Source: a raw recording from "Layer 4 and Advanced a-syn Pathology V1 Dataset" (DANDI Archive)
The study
The authors inject alpha-synuclein preformed fibrils, which seed Lewy-like aggregates, into mouse primary visual cortex (V1) and image neuronal calcium in vivo, in layer 4 at 3-6 months and in other mice at an advanced stage.

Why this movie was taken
It is one of many recordings collected to follow V1 activity after injection. Live Scnn1a-Cre:GCaMP8s mouse 1004, 6 months after injection; the file does not say whether it got fibrils or was a control. Two-photon imaging of GCaMP8s, targeted mainly to layer 4 excitatory neurons; it brightens when they fire and does not label aggregates. The run is labelled DG, read as drifting gratings; stimulus times are not stored. Left: fluorescence. Right: dF/F of the same field against each pixel's 30th percentile in this clip, black 0% to white +48%; fine speckle is noise, embossed edges are tissue motion. Excerpt of raw frames 302-901 of 1500 (10 Hz), 4 averaged per frame (0.4 s), 0-59.6 s. Rigidly aligned and smoothed; bleaching not corrected. Scale not recorded; view may be rotated or mirrored.

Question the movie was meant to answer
Which labelled cells, if any, change in fluorescence during the visual stimulation run, when, and how are any changes distributed over the field and time?

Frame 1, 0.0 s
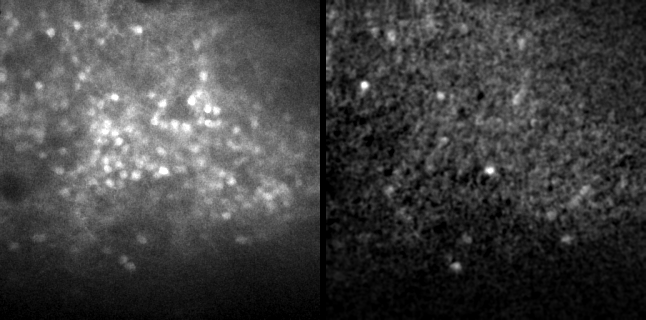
The labelled cells are mainly layer 4 excitatory neurons of mouse V1, the main cortical target of visual input relayed from the retina by the thalamus. When such a neuron fires, calcium enters through voltage-gated channels and GCaMP8s brightens within tens of milliseconds, then fades over a few hundred milliseconds or more as calcium is cleared. In mouse V1 generally, about 90% of layer 4 neurons respond to drifting gratings, many preferring particular orientations or directions [PMC7092962], so gratings should recruit changing subsets. Alpha-synuclein aggregates could disturb synaptic drive or excitability, but this animal's treatment is unknown and aggregates are not labelled.

At this moment the population is sparsely active. Dozens of somata are packed through the middle of the field in a hazy background, probably neuropil and out-of-focus cells, and that diffuse signal is itself modestly above baseline over the cluster and the tissue above it. Only a few somata rise clearly above it: one at the lower edge of the dense cluster, one in the sparser tissue beside it and, more weakly, one below it. Most resting-bright cells rise no more than the tissue around them, so their brightness probably reflects indicator level or resting calcium rather than current firing. Without stimulus times, these events could be grating-evoked or spontaneous.

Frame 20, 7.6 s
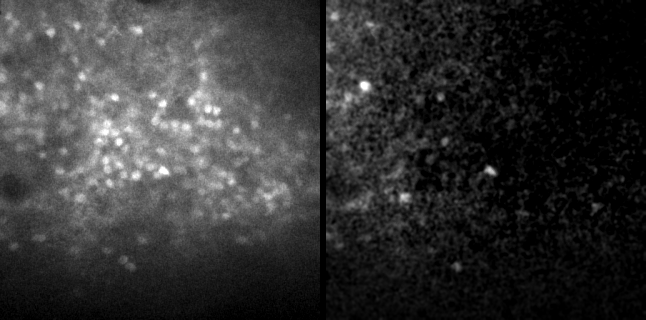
The layer 4 population is swept by a strong shared rise at about 5–6 s, while single neurons keep different schedules. The diffuse signal climbs at 5.2 s, dips, then peaks at 6.0 s across nearly the whole field, reaching about 24% above baseline, and has largely gone by 6.8 s. The pattern of somata barely changes as this happens, so shared activity in dendrites and axons explains it better than tissue motion. In superficial mouse V1, neuropil responds to gratings more reliably than nearby somata do [PMC5519560], so visual drive is possible; arousal is another.

The neuron at the lower edge of the dense cluster stays above baseline throughout, strongest near 2.4–3.6 and 6.4–7.2 s. GCaMP8s usually decays much faster than this, so the cell is probably firing repeatedly. The neuron in the sparser tissue beside the cluster fades by about 3 s, rises modestly during the shared event and is strong again by 7.6 s. One of a close pair in the sparse tissue below the cluster flares at 0.4–0.8 s and fades by 2 s, and others peak briefly: one inside the cluster at 2.4 s, one at its upper border near 6.4 s and one at its lower edge at 7.6 s. This staggered recruitment would fit cells tuned to different gratings, but spontaneous firing fits too.

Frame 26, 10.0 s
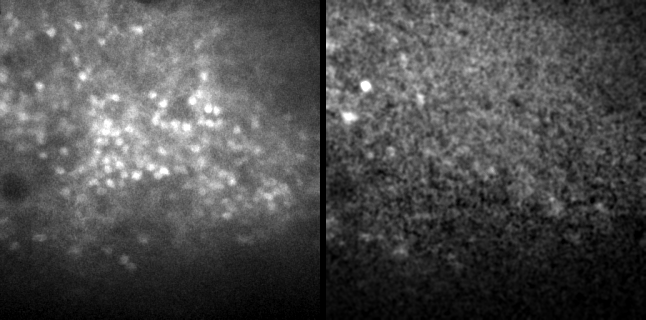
The diffuse signal between the somata rises abruptly across much of the field at 10.0 s, from about 7 to 20% above baseline within 0.4 s and 4 s after the previous strong rise, while individual layer 4 neurons keep separate schedules. Shared activity in dendrites and axons, from a visual drive or an arousal change, could produce this. The somata keep their positions and their relative pattern in this frame, which makes axial motion a weaker explanation. A 4 s spacing would suit repeated grating presentations, but two rises cannot establish one.

The neuron in the sparser tissue beside the cluster stays strongly above baseline from 7.6 to 10.0 s, longer than GCaMP8s decay from one brief burst, so it is probably firing repeatedly. A nearby cell becomes clear by 8.8 s and is much brighter at 10.0 s, suggesting later recruitment. The long-active neuron at the cluster's lower edge instead declines after 8.0 s and barely exceeds the raised background at 10.0 s, consistent with reduced firing, while a neighbour shows a weak signal from 8.8 to 9.6 s.

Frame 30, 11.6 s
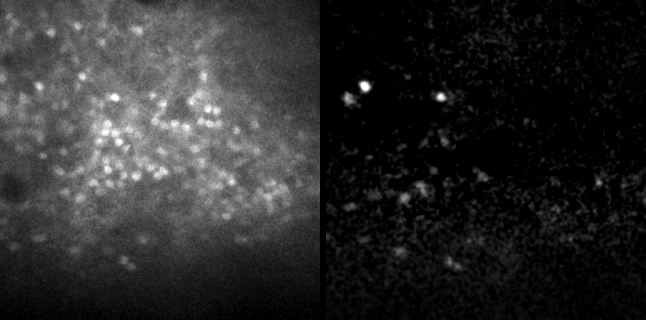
Firing shifts among neighbouring layer 4 neurons while the diffuse signal collapses. The neuron in the sparser tissue beside the cluster dims from 10.0 to 10.8 s, then is bright again at 11.2 and 11.6 s, so its calcium was probably clearing before a new burst. Its partner fades by 10.8 s, and a different cell close by is active at 11.2 and 11.6 s. A neuron at the upper border of the dense cluster rises at 10.8 s, peaks near 11.2 s and stays bright at 11.6 s. These somata stand out as their surroundings darken, so local firing explains them better than a field-wide change.

The background falls in steps, then drops to or below baseline across most of the field between 11.2 and 11.6 s. Shared neuropil activity may have ended, but axial motion probably contributes: somata near the cluster's lower edge show adjacent bright and dark patches at 10.4–11.2 s, making their signals less certain.

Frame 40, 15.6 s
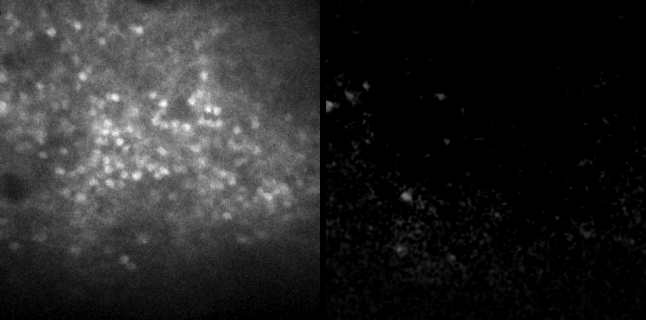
The layer 4 population goes through another brief, field-wide rise and then becomes quieter. The neuron at the upper border of the dense cluster dims gradually from 12.4 to 13.6 s, and the one in the sparser tissue beside it is also dimmer by 13.6 s. Both declines outlast the usual GCaMP8s decay, so firing probably tapered rather than stopping at once.

The diffuse signal starts to rise at 14.0 s, covers almost the whole field at 14.4 s, weakens at 14.8 s and is gone by 15.2 s. At its peak the somata soften and gain much less signal than the tissue between them, so a focus shift probably contributes here. Even so, the strong rises at 6.0, 10.0 and 14.4 s are now about 4 s apart. Repeated grating presentations could pace them; without stimulus times this remains a guess.

During this rise a cell at the field's edge, beyond the sparse pair, becomes active and is strongest at 14.8 s, while the long-active sparse-tissue neuron holds its signal until then. By 15.6 s both are weak, while a cell at the cluster's lower edge remains modestly raised.

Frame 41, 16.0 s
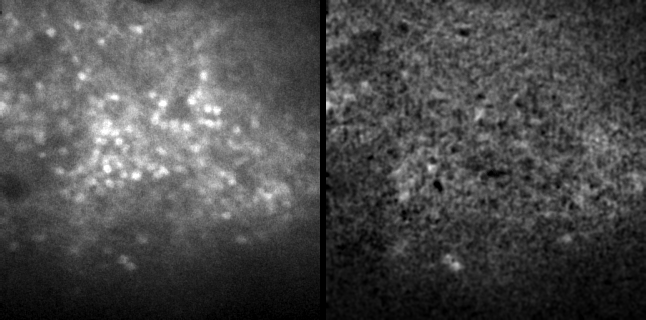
The diffuse signal between the layer 4 somata rises again across nearly the whole field, going from below baseline to about 18% above it within 0.4 s. GCaMP8s is fast enough to report a shared burst in dendrites and axons at this speed, but tissue movement probably contributes much of the change. In the dense cluster, one soma brightens right beside a patch that drops sharply, another patch nearby goes dark, and several somata lose or gain definition, as expected if cells shift through the focal plane. A movement or arousal episode could cause both brain motion and real activity.

This rise comes only about 1.6 s after the one at 14.4 s, out of step with the roughly 4 s spacing of the rises at 6.0, 10.0 and 14.4 s. A separate movement or arousal event therefore suits it better than another cycle of the same drive. A close pair of somata in the sparse tissue below the cluster stands out above the raised background and may be firing, one of them being the cell that flared at 0.4–0.8 s, but one frame cannot exclude a focus change.

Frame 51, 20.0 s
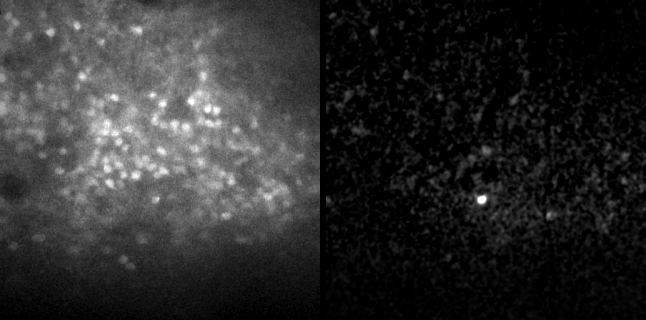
A single layer 4 neuron just below the dense cluster fires strongly at 20.0 s, while the rest of the field is near baseline. Its soma, inconspicuous at 16.0 s, has at most a trace of signal at 19.2 s and reaches the top of the dF/F range by 20.0 s. That fast, compact rise in still, dark surroundings, without a dark edge directly beside it, fits a burst of spikes much better than tissue motion. Whether a grating or spontaneous input drove it is unknown.

The preceding episode looks partly mechanical: at 16.8–17.2 s the cluster's somata blur and its middle drops below baseline while the margins stay raised. The diffuse signal returns at 18.0 s, then fades by 19.2 s as the somata sharpen. The pair below the cluster fades over the same period, so refocusing could explain its signal as well as declining firing. Near the field's edge, one neuron peaks around 17.2–18.0 s and another is bright at 18.8–19.2 s, probably firing in turn.

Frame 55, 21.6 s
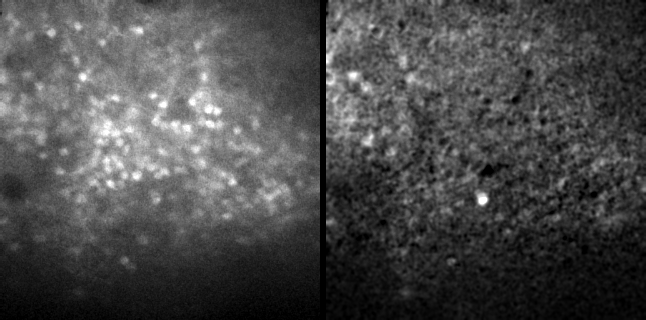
The neuron just below the dense cluster keeps firing while a new diffuse rise spreads around it. Its soma stays near the top of the dF/F range from 20.0 to 21.6 s, much longer than GCaMP8s usually takes to decay after one brief burst, so spiking was probably sustained or repeated. This supports the earlier reading of real activity. Its softer outline and reduced raw brightness at 21.6 s could mean declining calcium, a focus shift, or both.

The diffuse signal builds differently from the earlier abrupt rises: it starts weakly on the far side of the cluster at 20.4 s, then strengthens and extends at 21.6 s. Shared neuropil activity is possible, but somata soften and edged texture appears at 21.6 s, so motion probably contributes. A patch at the cluster's lower edge stays below baseline from 20.8 s, perhaps a cell that is quieter or out of focus. In the tissue flanking the cluster, one cell is raised from 20.8 s and others stand out only at 21.6 s; the first is the better candidate for firing.

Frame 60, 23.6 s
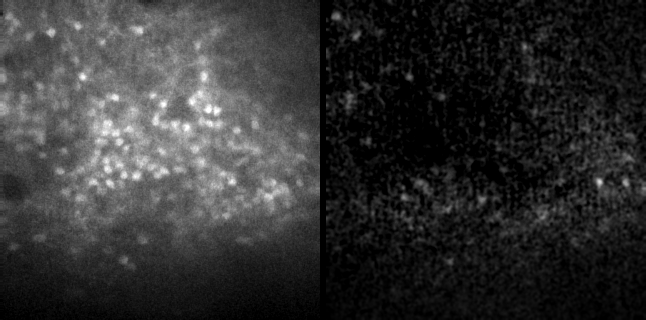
The neuron just below the dense cluster stops firing strongly. Its soma is still bright at 22.0 s, shrinks to a compact signal at 22.4 s and is weak from 22.8 s, although a small excess lingers to 23.6 s. Its strong phase, which began between 19.2 and 20.0 s, has lasted about 3 s. The decline from 21.6 s probably reflects spiking that slowed before it stopped, with GCaMP8s then clearing. Tissue movement at 22.8 s, when dark-edged texture spreads through the cluster, may exaggerate the last step.

In the tissue flanking the cluster, two neighbouring cells stay raised to 22.4 s, when a third stands out, and all fade by 23.6 s. They outlast part of the diffuse decline, so firing probably contributes. At the opposite margin, one soma brightens at 23.2 s and another is clear beside it at 23.6 s, both good candidates for newly recruited neurons.

The diffuse signal falls to or below baseline over most of the cluster by 23.6 s as somata sharpen, which favours refocusing as a large part of this rise and fall, perhaps alongside fading neuropil activity.

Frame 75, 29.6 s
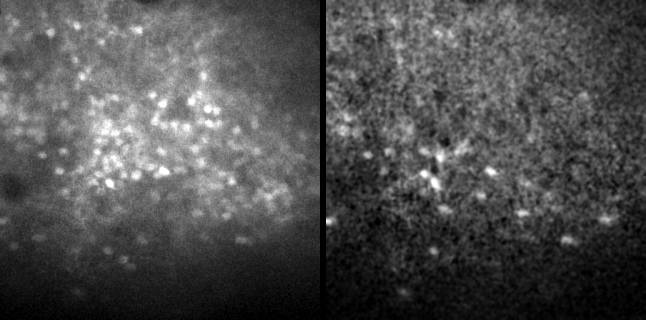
The layer 4 population moves from near silence through two shared rises, about 4 s apart, to its broadest recruitment so far. After a quiet 24.8 s, diffuse signal spreads across the field from 25.2 to 26.0 s and again at 27.2 s, then collapses to near baseline at 28.0–28.4 s. During the first rise, the cell near the sparse-tissue neuron that was active at 10.0 s becomes strong from 25.2 to 26.0 s and fades over the next second, outlasting one brief burst. The neuron at the cluster's lower edge, modestly raised at 25.6 s, peaks at 26.4 s, weakens by 28.8 s without reaching baseline and brightens again at 29.6 s, so it probably fired repeatedly.

At 29.6 s, several cells in the cluster and the sparser tissue below stand out together as diffuse signal returns, more of them than in any earlier frame even against their raised surroundings. A shared visual or arousal drive could recruit them together. Dark patches beside some cluster somata mean movement may contribute, but the somata do not blur generally. The spacing from the 25.6 s rise again suits a drive repeating about every 4 s. One sparse-tissue cell was already active at 27.2 and 28.8 s, making it an especially strong candidate for real firing.

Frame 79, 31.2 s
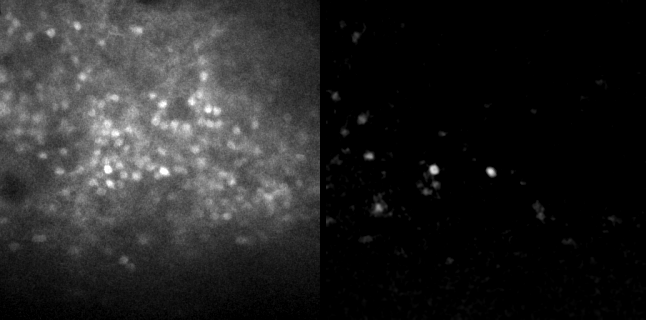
Two layer 4 neurons in the dense cluster are clearly active at 31.2 s, after the broad rise collapses. The one at the cluster's lower edge strengthens from 29.6 to 30.4 s and stays bright as its surroundings fall to or below baseline, so sustained or repeated firing is likely. The second appears between 30.8 and 31.2 s. Its site was a dark patch at 29.6 s, so refocusing may add to the jump, but most neighbours show no comparable rise, which favours a new burst of spikes.

A neuron in the tissue flanking the cluster is strong from 30.0 to 30.8 s and dimmer by 31.2 s, consistent with slowing fire and calcium clearance.

The diffuse signal peaks at 29.6–30.0 s, about 20% above baseline, and is gone by 31.2 s. Many of the cells bright at 29.6 s still exceed their surroundings at 30.0 s, then fade with it over about a second. A brief shared volley, followed by calcium clearance, fits this well; movement may have inflated some of the signals, but it need not explain the recruitment.

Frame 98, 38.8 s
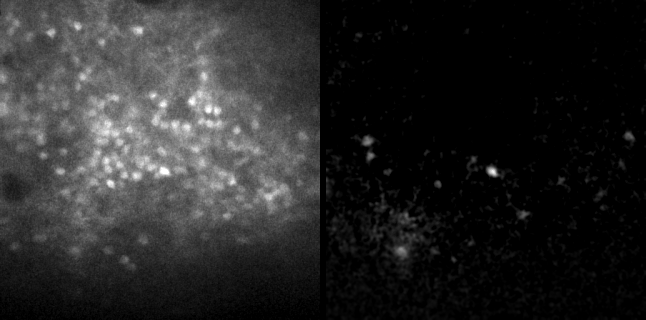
The neuron at the dense cluster's lower edge fires in separate bouts while its neighbours take brief turns. It weakens by 32.4 s, is strong from 34.8 to 36.0 s, dims through 36.4–37.6 s and is bright again at 38.8 s in quiet surroundings. Recurrent spiking, with calcium clearing between bouts, fits best; repeated grating presentations or spontaneous input could drive it. The dark patch at its edge at 33.6 s probably reflects movement, so that drop is a poor measure of its firing.

The second cluster neuron fades by 32.4 s as the cell just below it, bright from 32.0 s, takes over. A neuron flanking the cluster is strongly active from 36.0 to 37.6 s but nearly silent at 38.8 s, and one on the far flank flares at 35.2 s.

The diffuse signal comes and goes: it is widespread at 33.2–33.6 s, about 4 s after the 29.6 s rise, returns at 35.2 s, drops below baseline at 35.6–36.0 s and rises once more near 36.8 s before a quiet 38.8 s. Blurred somata and streaked texture at 35.2 s show that movement contributes then. A hazy patch appears in the sparse tissue below the cluster at 38.4–38.8 s around a newly bright soma, perhaps the dendrites of one firing cell or several out-of-focus neighbours.

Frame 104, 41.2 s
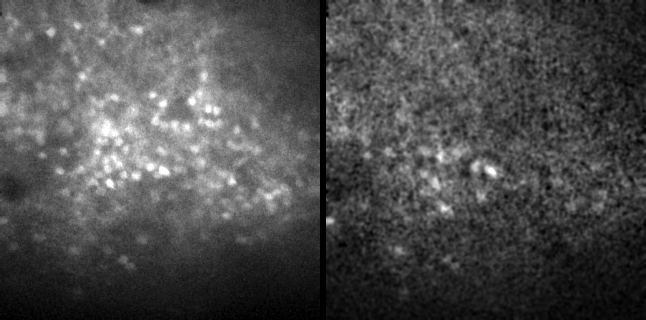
Recruitment spreads through the lower part of the dense cluster before a field-wide diffuse rise becomes strong. The neuron at the cluster's lower edge stays active from 38.8 to 41.2 s, peaking near 39.6 s in fairly quiet surroundings, so this bout probably reflects sustained or repeated spiking. By 40.4 s several other cluster cells and one just below it stand out, and by 41.2 s an immediate neighbour of the lower-edge neuron is raised too. Shared visual or arousal-linked drive could recruit them together.

The diffuse signal flickers weakly at 39.6 s, then builds from 40.4 to 41.2 s, more gradually than the earlier abrupt rises. Neuropil activity is plausible, but somata soften and two active spots merge into a streak at 40.8 s, so movement probably contributes and makes the latest recruits uncertain.

In the sparse tissue below the cluster, the surrounding patch is mostly gone by 39.2 s, yet its soma stays weakly raised in most frames, consistent with modest firing.

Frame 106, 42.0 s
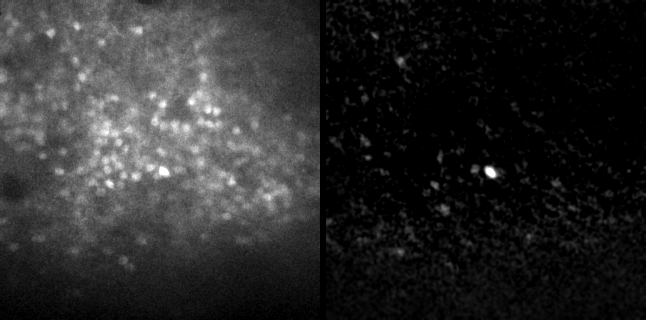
The neuron at the dense cluster's lower edge fires harder as the activity around it falls away. Its soma gains signal from 41.2 to 42.0 s while most of the field drops to or below baseline, so new or sustained spiking fits better than a shared rise or simple refocusing, which should not brighten this one cell so selectively. Its current bout has now lasted over 3 s, well beyond GCaMP8s decay from one brief burst.

The neuron just below the cluster is still strong at 41.6 s but weak by 42.0 s, consistent with spiking stopping and calcium clearing. The lower-edge neuron's neighbour stays faintly raised, perhaps from modest firing. The other cluster cells that exceeded their surroundings at 41.2 s fade with the diffuse signal within 0.8 s. A brief shared volley would look like this, although movement or neuropil spillover may have enlarged it.

Beyond the cluster's upper side, one soma stands out at 41.6 s and remains weakly raised at 42.0 s, possibly a brief burst.

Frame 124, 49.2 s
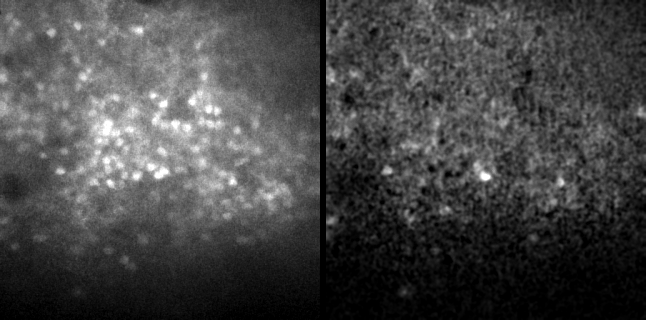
Activity at the dense cluster's lower edge passes from one layer 4 neuron to another. The long-active lower-edge neuron weakens from 42.0 to 45.6 s and stays only modestly raised at 46.8 s, slower than GCaMP8s clears calcium, so its firing probably tapered. At 47.2 s a cell pressed against it, about a soma's width away, switches on; raw fluorescence shows two touching bodies. This second neuron is strongest at 47.6 s and declines slowly to 49.2 s, while the first is almost quiet by 48.4 s, so the second was probably firing anew; a small shift would not explain the sustained signal well. Such close neighbours could have contaminated each other's signals in earlier bouts.

The flanking neuron that fired at 36–38 s is faint at 48.0 s and clearer at 49.2 s; another, on the far flank, also stands out at 49.2 s. Both are plausible recruits.

The diffuse signal is widespread at 44.4 s, retreats to one side by 45.6 s, vanishes by 46.8 s and returns weakly at 47.2 s. It falls below baseline at 48.4 s and then jumps to about 17% at 49.2 s. Edged texture at 44.4 s suggests movement then; at 49.2 s the somata keep their pattern, so shared neuropil activity is more plausible despite a few dark patches.

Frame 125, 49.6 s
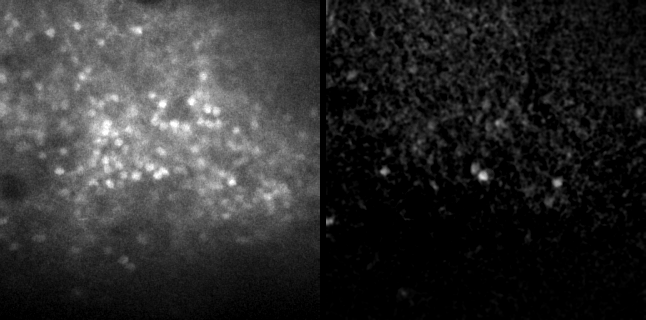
Four layer 4 neurons probably keep firing, or at least keep raised calcium, as the shared signal around them collapses within 0.4 s. The second neuron of the touching pair at the dense cluster's lower edge holds its signal, so its bout has lasted from 47.2 s, longer than GCaMP8s usually takes to clear one brief burst. A soma on its upper side, visible since 49.2 s, now separates cleanly from it as a weaker signal, modest firing of its own rather than just spillover. This is a third cell, lying on the opposite side from the pair's long-active first neuron, which is quiet. The neuron on the far flank stays strong against a now dark background, which makes it a convincing recruit. The one at the cluster's near side persists but weakens.

The diffuse signal falls to or below baseline across the lower half of the field and thins above. Somata shift slightly in this step and the dark patches go, so refocusing after movement may explain part of the drop, with fading neuropil activity also likely. One weakly raised soma inside the cluster is uncertain.

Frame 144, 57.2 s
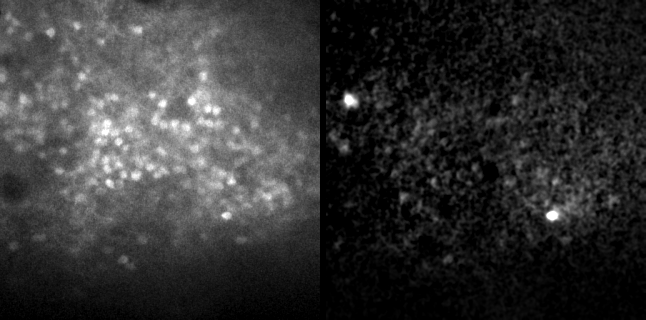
The layer 4 population falls to its quietest state in the frames so far, then resumes firing through a few strong, separate bursts. The four cells raised at 49.6 s are weak or at baseline by 50.8 s. By 52.4 s the diffuse signal is about 11% below baseline although many somata are still defined, which would fit a lull in neuropil activity, with axial motion possible.

At the cluster's lower edge, activity moves to a third cell, the one that separated from the upper side of the touching pair at 49.6 s. It switches on at 52.8 s, reaches the top of the dF/F range near 54.0 s, then shrinks through 54.8 and 56.0 s and is nearly gone by 57.2 s. This slow decline suggests tapering spikes. The touching pair's second neuron stays modestly raised until about 54 s. The dark patch beside them from about 53 s is the site of the long-active first neuron, now below its own baseline; it is probably quieter than before, with a focus shift possible.

By 57.2 s two distant neurons are strongly active: the cell close to the sparse-tissue neuron that fired at 11.2–11.6 s, on by 56.4 s, and one below the cluster's far flank, on by 56.8 s. Their compact signals favour new bursts. Shared visual drive or coincidence could explain their timing.

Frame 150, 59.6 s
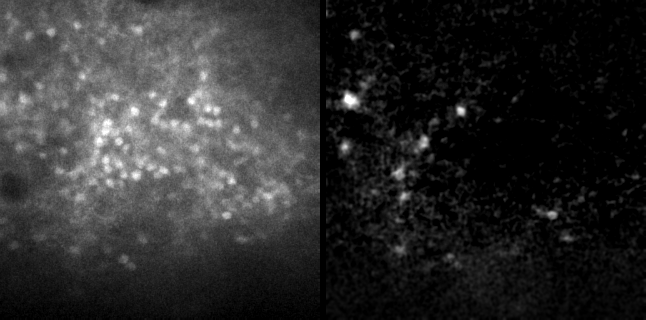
Layer 4 neurons on both sides of the cluster fire in overlapping turns rather than in a sequence across the field. The neuron below the far flank stays strong to 58.4 s, then weakens, and a cell just above it is bright only around 58.0–58.4 s, consistent with a brief burst and calcium clearance.

In the sparse tissue on the other side, the neuron active since 56.4 s dims through 58.0–58.8 s and brightens again at 59.2–59.6 s, probably a second bout. Its neighbour peaks near 58.4–58.8 s, during that dip, so shared motion is unlikely to explain both. Another cell farther along this margin peaks at 59.2 s. A neuron at the dense cluster's upper border, a different cell from the one active there near 11 s, builds from 58.8 s and stands out against dark surroundings by 59.6 s, fitting sustained firing.

The diffuse signal rises to about 16% at 58.0 s and largely collapses by 58.4 s with little edging, so neuropil activity is plausible. By 59.6 s it is near baseline over much of the field, but small changes in the soma pattern leave newly raised cluster cells less certain.

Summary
Layer 4 excitatory neurons in V1 receive visual drive from the thalamus and recurrent input from one another. Their spikes admit calcium, which GCaMP8s reports. Over this minute a few neurons at a time fired in staggered bouts, on top of brief shared rises that tended to recur every 4.0 s.

The neuron at the dense cluster's lower edge was active over most of 0–9 s, then through 25.6–32.4 s and from 34.8 s until it tapered by about 46.8 s. A cell touching it took over from 47.2 s, and a third neighbour fired from 52.8 to about 57 s while the first was at its dimmest. Another neuron, just below the cluster, fired for about 3 s from 19.6 s. From 56.4 to 59.6 s, cells on both sides of the cluster fired in overlapping turns.

Diffuse rises of about 10–24% included those near 6.0, 10.0, 14.4, 18.0, 21.6, 25.6, 29.6–30.0, 33.2, 41.2, 49.2 and 58.0 s. The largest was at 6.0 s. The 4.0 s rhythm is not perfect: some rises, as at 16.0 s, fall outside it. Movement was clear near 16–17, 22.8, 35.2 and 40.8 s, but several large rises, including 6.0, 10.0 and 49.2 s, left the soma pattern unchanged, which favours neuropil activity. Lulls occurred near 15.2, 28.0 and 52.4 s.

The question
The movie answers this partly. Individual neurons clearly change fluorescence, sparsely and at different times: 20.0 s (below the cluster), 42.0 s (lower edge) and 59.6 s (sparse tissue and cluster's upper border) are the best frames, because compact somata brighten while their surroundings stay dark. Active cells lie throughout the labelled field, with repeated activity at the cluster's lower edge. The broadest recruitment came at 29.6 s, when roughly a sixth of the cells followed exceeded their surroundings. The 4.0 s rhythm is also present in somata after their surroundings are subtracted: about a third carry it. Another mouse's grating run showed a weaker 4.0 s rhythm and two spontaneous runs did not, so it probably reflects the grating cycle. A second grating run from this mouse showed at most a trace. Without stimulus times, neither this link nor any tuning is proved. Steadily active cells could be missed by this baseline. With treatment unknown, the movie says nothing about alpha-synuclein's effect.

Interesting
1. The 4.0 s rhythm in neuropil and somata. Repeated gratings are the likeliest cause; rhythmic arousal or movement is an alternative, but image-pattern stability did not share the period. I am fairly confident of the rhythm, moderately of its cause. Align the frames to stimulus times and compare with grey-screen activity.

2. The lower-edge neuron is active in bouts lasting many seconds, longer than GCaMP8s decay from one brief burst and longer than one 4 s cycle. This could mean drive by several gratings, recurrent excitation or raised excitability. I am fairly confident of the bouts, not of their cause. Record spikes from identified cells across directions.

3. Three close neighbours take turns from 42.0 to 57 s. They may have different tuning despite near contact, or the order may be chance. My confidence is moderate, because touching cells' signals can mix. Segment them at higher magnification, subtract neuropil and measure all three across repeated directions; a calcium-insensitive red marker would separate focus shifts from firing.

